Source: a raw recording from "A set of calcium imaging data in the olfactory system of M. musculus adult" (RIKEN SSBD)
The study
Two-photon GCaMP imaging of olfactory sensory neurons and of mitral/tufted cell dendrites in living adult mice under controlled nasal airflow. Across the collection, airflow rate, odor, dilution and periodic versus continuous airflow are varied; each movie is one trial.

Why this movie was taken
It is one trial of a concentration series with odor mixtures. The mouse is tracheotomized, with artificial sniffing, one cycle per 0.6 s (inferred). The odor is a mixture containing benzaldehyde, 1:900 (inferred from the file label; proportions unknown). GCaMP3 reports calcium in the olfactory bulb, inferred to be in mitral/tufted dendrites in glomeruli. Both panels show the same 509 x 24 µm strip, 0.66 µm per pixel. Top: gray fluorescence, lightly smoothed. Bottom: dF/F against the mean of 48-53 s, 4 µm blur: black no change, red +30%, yellow +80%, white +150% or more (clipped), blue -25%, cyan -50%. 207 frames, 0.106 s apart, each the mean of 3 scans, cover 48.0-69.8 s of a 73 s recording. Stimulus times are not recorded; onset near 55 s is inferred from other sampled trials' signals. Motion and bleaching are uncorrected and detector offset is not subtracted. The strip shows only a thin slice of tissue.

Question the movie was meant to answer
Does fluorescence in this strip change during the trial and, if so, where, when and in which direction?

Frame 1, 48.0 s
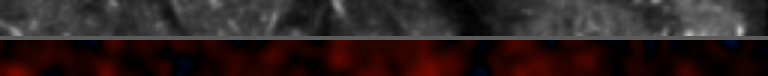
Mitral and tufted cells, the output neurons of the olfactory bulb, are at rest or nearly so, before the presumed odor onset near 55 s. Each principal cell usually sends one apical dendrite into a single glomerulus, where its tuft receives glutamate from sensory axons expressing one receptor type. Depolarization and spikes let calcium into the tuft, and GCaMP3 reports it with a lag of tenths of a second. Periglomerular and short-axon cells inhibit these tufts and the sensory terminals, so an odor can raise or lower calcium.

In this strip, broad patches of textured neuropil, probably glomerular tufts, are separated by dark gaps that may be vessels or regions with little indicator. Bright resting fluorescence reflects indicator amount as well as calcium, so it does not by itself mark active cells.

The tracheotomy uncouples nasal airflow from breathing, so artificial sniffs set when odor reaches the epithelium. Sensory neurons can also respond to airflow itself. The trial asks which glomeruli the mixture recruits or suppresses. For now, calcium signal sits slightly above the baseline mean, most clearly in the middle neuropil. This could be sniff-driven or spontaneous activity, but bleaching, slight motion or noise could produce it too; one frame cannot decide.

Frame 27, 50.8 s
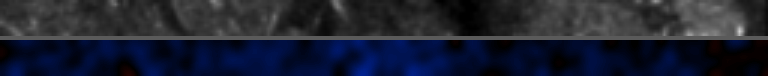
The tufts show no sustained response; their calcium signal pulses with the artificial sniff from the first cycle on. Near-end and middle neuropil peaks near 48.6, 49.2, 49.8 and 50.4 s, one pulse every 0.6 s, and falls between. The swing is largest in the middle neuropil, about 7% either side of baseline, and about 4-5% in the neighbouring near-side patches. The present low, near 50.8 s, is one trough of this rhythm and not evidence of inhibition. Equal peaks over five cycles give no sign of bleaching.

Sniff-locked sensory input explains this well. In anesthetized mice without odor, sensory axons, most tufted cells and some mitral cells follow each inhalation, in part because sensory neurons feel airflow (PMC7378796). GCaMP3's slow decay would blunt each cycle. Neuropil beyond the widest dark gap pulses more weakly, about 3% either way, and roughly one frame later, so the tissue does not brighten as one sheet. Sideways displacement in step with the sniff is tiny, but a small change of focus could still add to the signal.

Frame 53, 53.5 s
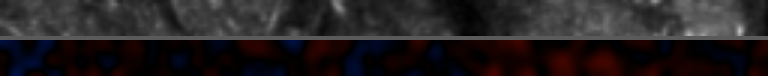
The tufts still show no odor response and keep the same sniff rhythm, with a stable offset between the two sides of the widest dark gap. Middle and near-side neuropil peaks near 51.0, 51.6, 52.2, 52.8 and 53.4 s, with swings no smaller than before, so airflow drive is neither adapting nor drifting. Neuropil beyond the gap follows each time by about 0.1 s and at less than half the size. At 53.5 s the middle neuropil has already fallen back to baseline while the far side is at its small peak.

Such a fixed delay fits glomeruli whose sensory neurons feel the airflow at different times or with different strength. It could also reflect a different mix of cells, since tufted and mitral cells prefer different sniff phases without odor (PMC7378796). Rigid movement of the whole strip would not be expected to delay one side, although uneven tissue movement could contribute. This 0.6 s pulse is the background against which any odor response must stand out.

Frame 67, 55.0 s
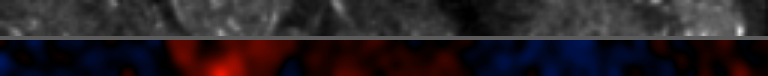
Two neighbouring tufts have probably begun to respond to the odor. Between 54.9 and 55.0 s, calcium signal in the neuropil between the narrow oblique dark gap and the bright slanting process goes from about 5% below baseline to about 11% above on average, reaching 30% only in one small spot. The patch is about 70 µm across, the size of one mouse glomerulus, and its rise stops at those borders. The middle neuropil beside the widest gap rises in the same frame, from about -8% to +4%. Until now both pulsed every 0.6 s with peaks of only 4-7%, and at this point of the cycle they should still be slightly low, so the excess is about 15% in the first tuft and 8% in the second.

Near-end neuropil and that beyond the widest gap stay slightly low, which argues against tissue movement. The likely cause is mixture components exciting the receptor types that feed these glomeruli, so their mitral/tufted dendrites take in calcium. An unusually strong airflow response is possible until the rise persists or repeats.

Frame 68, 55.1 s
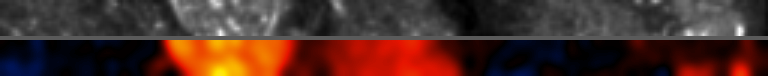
The two tufts keep taking in calcium together, so the mixture is probably recruiting at least two glomeruli with different strengths. In about 0.1 s, calcium signal in the first tuft climbs from about 11% to 50% above baseline on average, up to 70% in places. Neuropil between it and the widest dark gap goes from about 4% to 26%, across nearly 80 µm, again about one glomerulus. Both left their airflow rhythm in the same frame, so the second tuft is weaker rather than later. A weakly raised band, near 10%, separates the two, which fits separate inputs better than calcium spreading through continuous tissue.

Such a steep rise probably reflects many mitral/tufted dendrites depolarizing together as sensory axons fire within one sniff. Bright neuropil at the far end rises patchily by less than 10%. Tissue just beyond the widest gap stays near baseline. The near end stays slightly low just when its usual airflow pulse should be starting, so neither widespread excitation nor clear inhibition is evident yet.

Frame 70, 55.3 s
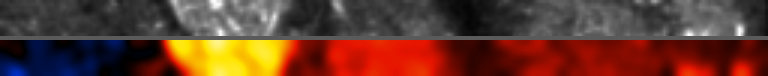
The first tuft's calcium rise has levelled off within one artificial sniff: signal reaches about 80% above baseline by 55.2 s, 100% in its brightest parts, and barely changes by 55.3 s. It is below the display's ceiling, so the slowing is real; calcium entry may be easing as this sniff's drive peaks, though GCaMP3's lag blurs the timing. The second tuft holds near 30-35%, so the two keep their different response strengths.

Neuropil beyond the widest gap now joins late, going from baseline to 13% and then 18%. Its airflow pulses before the odor peaked at only about 5%, so this is probably a weak first odor response, later and smaller than in the first two tufts. Far-end neuropil rises to about 15% with it.

The near end does the opposite: its airflow pulse, due near 55.2 s, does not appear, and signal stays 2-3% below baseline. Inhibition by periglomerular or short-axon cells recruited by the odor could cancel it, but a brief change of airflow as odor is switched on could do so too.

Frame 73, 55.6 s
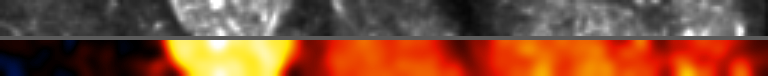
The tufts take a second, stronger step of calcium entry, and neuropil beyond the widest gap is now clearly recruited. After holding near 80% to 55.4 s, the first tuft climbs to about 110% above baseline, 130% in places; the second dips to 27%, then reaches about 42%. This comes about 0.6 s after the first rise, matching the artificial sniff: a fresh pulse of odor probably re-excites the sensory axons before GCaMP3 has decayed, so the signals stack. That repeat weakens a one-off spontaneous burst as the cause.

Beyond the gap, calcium signal hovers at 14-18% until 55.5 s, then jumps to about 50% in one frame. A weak first sniff followed by a strong second one suggests a glomerulus that needs more odor, which builds up in the nose over the first cycles; slower odor access or early inhibition could look the same. Bright far-end neuropil rises slightly earlier, reaching about 33% at 55.5 s.

Near-end neuropil only now climbs back above baseline, so it has skipped one airflow pulse without becoming steadily suppressed.

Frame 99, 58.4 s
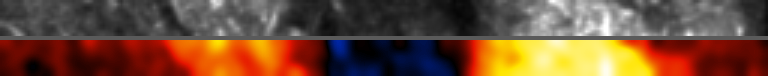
The tufts now pulse with every artificial sniff while their response levels diverge. Beyond the widest gap, the latecomer tuft climbs to peaks of 95% above baseline at 55.8 s, 116% at 56.5 s and almost 130% by 57.6 s, falling to 70-95% between sniffs. The first tuft's peaks ease from about 110% to 82% by 58.1 s, and the second's from 42% through 28%, 22% and 16% to about 12%, with troughs now touching baseline. The second is therefore losing its response gradually over about five sniffs. The latecomer peaks about 0.1 s after the first tuft, the delay it already had under airflow alone, so 58.4 s catches the near tufts in a trough and exaggerates the contrast.

One odor stream thus builds up in one glomerulus and fades in another, which argues against movement. Slow odor build-up suits the latecomer; sensory adaptation, presynaptic inhibition or inhibition from juxtaglomerular cells could curtail the second tuft. The latecomer's rise stops at an oblique border, and far-end neuropil past it falls to roughly 20%, so the two probably belong to separate glomeruli.

From about 57.8 s a round body at the first tuft's border, perhaps a juxtaglomerular cell, brightens from about 20% to 40%.

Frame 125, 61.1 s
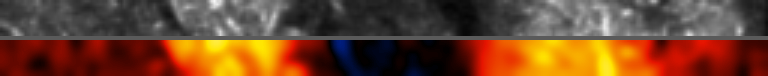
The latecomer tuft beyond the widest gap is now losing its odor drive, while the first tuft is driven for at least one sniff more. The latecomer's peaks ease from almost 130% above baseline at 58.8 s to 110% at 60.6 s, still with a full pulse each sniff; then it falls below all its recent troughs, and at 61.1 s it stays near 65% where earlier cycles were back near 100%. The first tuft's peaks slip only from 78% to about 66%, and it pulses normally at 61.0 s, so complete odor removal is not yet evident. A glomerulus that needs more odor to start could also be the first to lose its drive as odor thins; receptor adaptation or presynaptic inhibition is possible too.

The second tuft keeps its sniff pulse, but each cycle sits lower: peaks sink from about 9% to baseline and troughs from -5% to -11%. Airflow input therefore still arrives while something slowly pulls the tuft down, probably inhibition building around it, though withdrawal of resting input cannot be excluded.

The round body climbs further to roughly 55% and hardly pulses, so its calcium follows slower dynamics than the tuft it borders.

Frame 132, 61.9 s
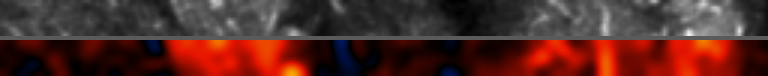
The latecomer tuft now loses most of its remaining response, probably because its odor input has stopped. Its calcium signal falls smoothly from about 65% above baseline to 20% on average, with a time constant near 0.6 s and no sniff pulse, as expected of GCaMP3 and calcium decaying without new entry.

The first tuft also drops, from about 65% to 26% by 61.4 s, and its next sniff peak at 61.7 s reaches only 39%, so odor delivery has probably ended and left a much smaller drive.

Two regions go the other way. The second tuft makes one last deep trough, near -12% at 61.4 s, then rises to about 8% by 61.7 s, higher than in the preceding five sniffs. Far-end neuropil climbs from about 17% to 30%. Release from odor-driven inhibition, or an excitatory response to odor offset, would explain rises that begin just as the neighbours fall; offset responses occur in a few percent of glomerular regions and juxtaglomerular cells in other work (PMC3578271). The round body holds near 60%.

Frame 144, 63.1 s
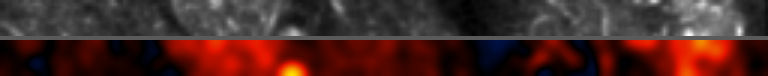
The first and second tufts now pulse together with the artificial sniff, and the second has climbed out of its low. From 62.0 to 62.3 s calcium signal rises from about 20% to 42% in the first tuft and from -4% to 22% in the second; both fall back and peak again at 62.9 s, 0.6 s later, near 39% and 26%. Near-end neuropil swings weakly in step. With the large odor response gone, airflow-driven sensory input, perhaps with residual odor, probably sustains these pulses. They are somewhat larger than before the odor, so the tufts may be more excitable, released from inhibition or still reached by some odor.

Each fall takes about 0.3 s, slow enough for GCaMP3, which in beating heart cells decays in about 0.2 s (PMC4630588), so movement is not needed to explain it.

The latecomer fades from about 20% to 5% without a pulse, although it pulsed with airflow before the odor; it has lost odor drive and its airflow response is not visible. A thin process inside it keeps its calcium longer, falling to about 13%. Far-end neuropil stays active at roughly 30-40%, and the round body reaches about 70%. Response duration thus differs sharply among neighbouring units.

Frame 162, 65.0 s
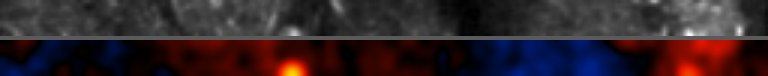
The first and second tufts keep following the artificial sniff while the sustained part of the first tuft's response drains away. Calcium signal peaks near 63.5, 64.1 and 64.7 s, 0.6 s apart, at about 33, 29 and 28% above baseline in the first tuft and 26, 25 and 23% in the second. Between peaks the first falls to 12%, then 8% by 65.0 s, and the second to about 4%. The swing itself does not shrink: it is about 10% either side of the mean in both, roughly twice its pre-odor size in the first tuft. Airflow could pace these pulses with residual odor or raised excitability enlarging them.

The latecomer sinks steadily from about 5% above baseline to about 8% below, and its processes dim. The 3% airflow pulse it had before the odor is now almost absent, under 1%. Loss of the pulse together with a low level is better explained by withdrawn sensory input or lasting inhibition than by drift or bleaching, which should leave a pulse. That also makes whole-field movement unlikely as the source of its neighbours' pulses.

Far-end neuropil eases to about 20%; the round body stays near 70%, hardly pulsing.

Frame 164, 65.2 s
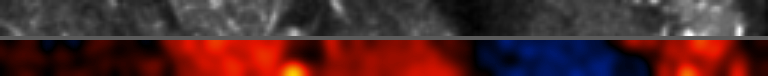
The first and second tufts take up calcium again on the next artificial sniff. From their trough at 65.0 s, the first climbs from about 8% above baseline to 16% and then 28%, and the second from 4% to 11% and 19%. The timing fits the 0.6 s rhythm. Both begin rising in the same frame, which suits a shared airflow-driven input to their sensory axons, though residual odor could still contribute.

Near-end neuropil moves weakly in step, from baseline to about 4%. Bright processes and borders barely shift sideways, and the latecomer stays near -8% through this rise, again without a sniff pulse; movement of the whole strip would be expected to touch it as well, so only a local focus change remains as an artefact. Far-end neuropil rises too, from about 20% to 26%, but is already near its peak one frame earlier than the tufts, so it follows the sniff at a slightly different phase. The round body holds near 70%.

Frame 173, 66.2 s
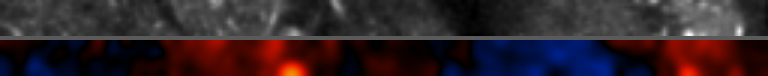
The first and second tufts complete another artificial-sniff cycle with no loss of peak response. Calcium signal falls from about 28% to 10% above baseline in the first tuft by 65.6 s and from 20% to 4% in the second. Both recover to about 31% and 22% near 65.9 s, then fall to 11% and 2% by 66.2 s. Matching peaks and troughs 0.6 s apart suggest that waning odor drive has given way to a steady rhythm, perhaps from airflow-excited sensory axons.

The waveform fits a calcium signal: each rise takes slightly less than 0.3 s and each fall slightly more, with the rise at least as steep as the fall. GCaMP3's slow decay would smooth a brief burst of spikes on each sniff into such a nearly symmetric wave.

The round body does not follow the sniff; it begins to ease from about 70% to the 50s, so its prolonged calcium signal is starting to clear. The latecomer stays near -9% without a clear pulse, consistent with persistently reduced activity. Far-end neuropil eases to roughly 15-25%, still with a small pulse.

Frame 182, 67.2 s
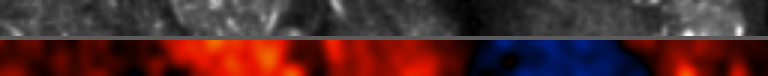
The first and second tufts have settled into a steady artificial-sniff rhythm, with no further loss of response. From 66.2 s, calcium signal in the first tuft goes from about 11% above baseline to 30% by 66.5 s, back to 11% at 66.8 s, and to 33% by 67.2 s; the second swings between about 2% and 22%. Near-end neuropil follows weakly. The peaks match those near 64-66 s, so odor drive is probably no longer draining away, and recurrent airflow-driven input, perhaps with residual odor, could sustain them.

The round body fades from the high 50s to about 45% across both cycles without rising and falling at the sniff, so its loss is better read as slow calcium clearance or fading spiking than as tissue shifting with each sniff.

The latecomer stays near -9% across both cycles, without a pulse, so its activity, including its airflow response, probably remains reduced. Far-end neuropil swings between about 12% and 21%, peaking slightly before the tufts.

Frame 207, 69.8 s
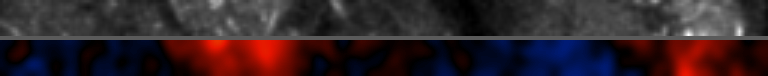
The first and second tufts end the movie still pulsing with the artificial sniff, and the first is slowly rising again. Its calcium peaks reach about 36% above baseline at 67.7, 68.3 and 68.9 s and 42% at 69.5 s, while its troughs climb from about 12% to 18%. The second keeps an even swing, from about 24% down to near 4%, lowest at the last frame. Because only one of the two neighbours creeps up, a late excitatory phase or rising excitability in that glomerulus is possible, though slow drift of a fraction of a micrometre could add to it. The common pulse is probably airflow-driven.

The round body loses its prolonged signal, fading from about 40% to 20% by 68.5 s and near 10% at the end, at high and low sniff phases alike. Calcium clearance is likely, though a small focus change could also dim it.

The latecomer remains at about -5 to -9%, with hardly a pulse, so its excitation has given way to a lasting deficit. Far-end neuropil swings around 17%. The mixture thus excited neighbouring glomeruli with different durations and aftereffects; lasting inhibition of the latecomer is plausible but unproven.

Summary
Mitral and tufted cells gather sensory input in glomerular tufts, where depolarization admits calcium that GCaMP3 reports. Each glomerulus usually serves one receptor type, so an odor mixture can drive neighbours differently. From 48.0 to 54.9 s the tufts only pulsed every 0.6 s with the artificial sniff, by about 3-7%, the side beyond the widest gap lagging by about 0.1 s. At 55.0 s two tufts began to rise together, to about 80% and 30% above baseline on the first sniff and 110% and 42% on the second. A latecomer beyond the gap responded weakly to the first sniff and strongly from the second, peaking near 130% at 57.6-58.8 s.

All three pulsed with every sniff. The second tuft faded over about five sniffs and by 60-61 s sat slightly below baseline. The latecomer gave its last full pulse at 60.6 s, the first tuft at 61.0 s. The latecomer then decayed to 20% by 61.9 s and about -8% by 65.0 s, losing even its airflow pulse, while the first two kept pulsing to 69.8 s.

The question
Yes: fluorescence changes, mainly upward. The movie answers where, when and in which direction clearly for the large responses between 55.0 and about 61 s, and reasonably for the smaller later ones. At 55.1 s the first two tufts are raised while tissue beyond the widest gap is not; at 58.4 s the latecomer is highest; at 61.1 s the second tuft is near or below baseline. Separate borders, different time courses and a pulse that vanishes in one tuft while its neighbours keep theirs argue against whole-field movement.

Odor causation is likely rather than proven within this trial, because stimulus times are unrecorded. Two sister trials of the same field, benzaldehyde mixture at 1:2700 and valeraldehyde mixture at 1:300, show the same 55.0-55.2 s onset and a loss of odor drive near 61-62 s.

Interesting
1. The latecomer starts after, and stops before, the first tuft. At 1:2700 the first tuft responds almost as strongly, about 100% at its peak, but the latecomer reaches only about 58%. A glomerulus that needs more odor would explain all three. I am fairly confident of the pattern, less of the cause; imaging sensory axon terminals with single components and a finer dilution series would test it.

2. The latecomer ends below baseline with its airflow pulse cut from about 3% to under 1%. After the weaker response at 1:2700 it returns to baseline and pulses again within seconds, so the deficit follows strong excitation and is not simple drift or bleaching. Reduced sensory input or lasting inhibition could cause it. Blank-air trials, longer recordings and presynaptic GABA-B block would separate them.

3. The second tuft sinks slightly below baseline late in the odor and jumps up near 61.7 s, as the neighbours fall. In the valeraldehyde trial it falls to about -14%, its pulse shrinks, and it recovers from about 62.2 s. Odor-driven inhibition with release at offset is likely; local GABA receptor block would test it.

4. A round body at the first tuft's border brightens from about 57.8 s, reaches about 70% around 63-65 s as that tuft weakens, then fades to about 10% by the end, hardly pulsing. It brightens in the 1:2700 trial too, so it is probably a real cell, perhaps juxtaglomerular, with slow calcium. Its identity is a guess; volume imaging, cell-type labels and targeted recording could resolve it.

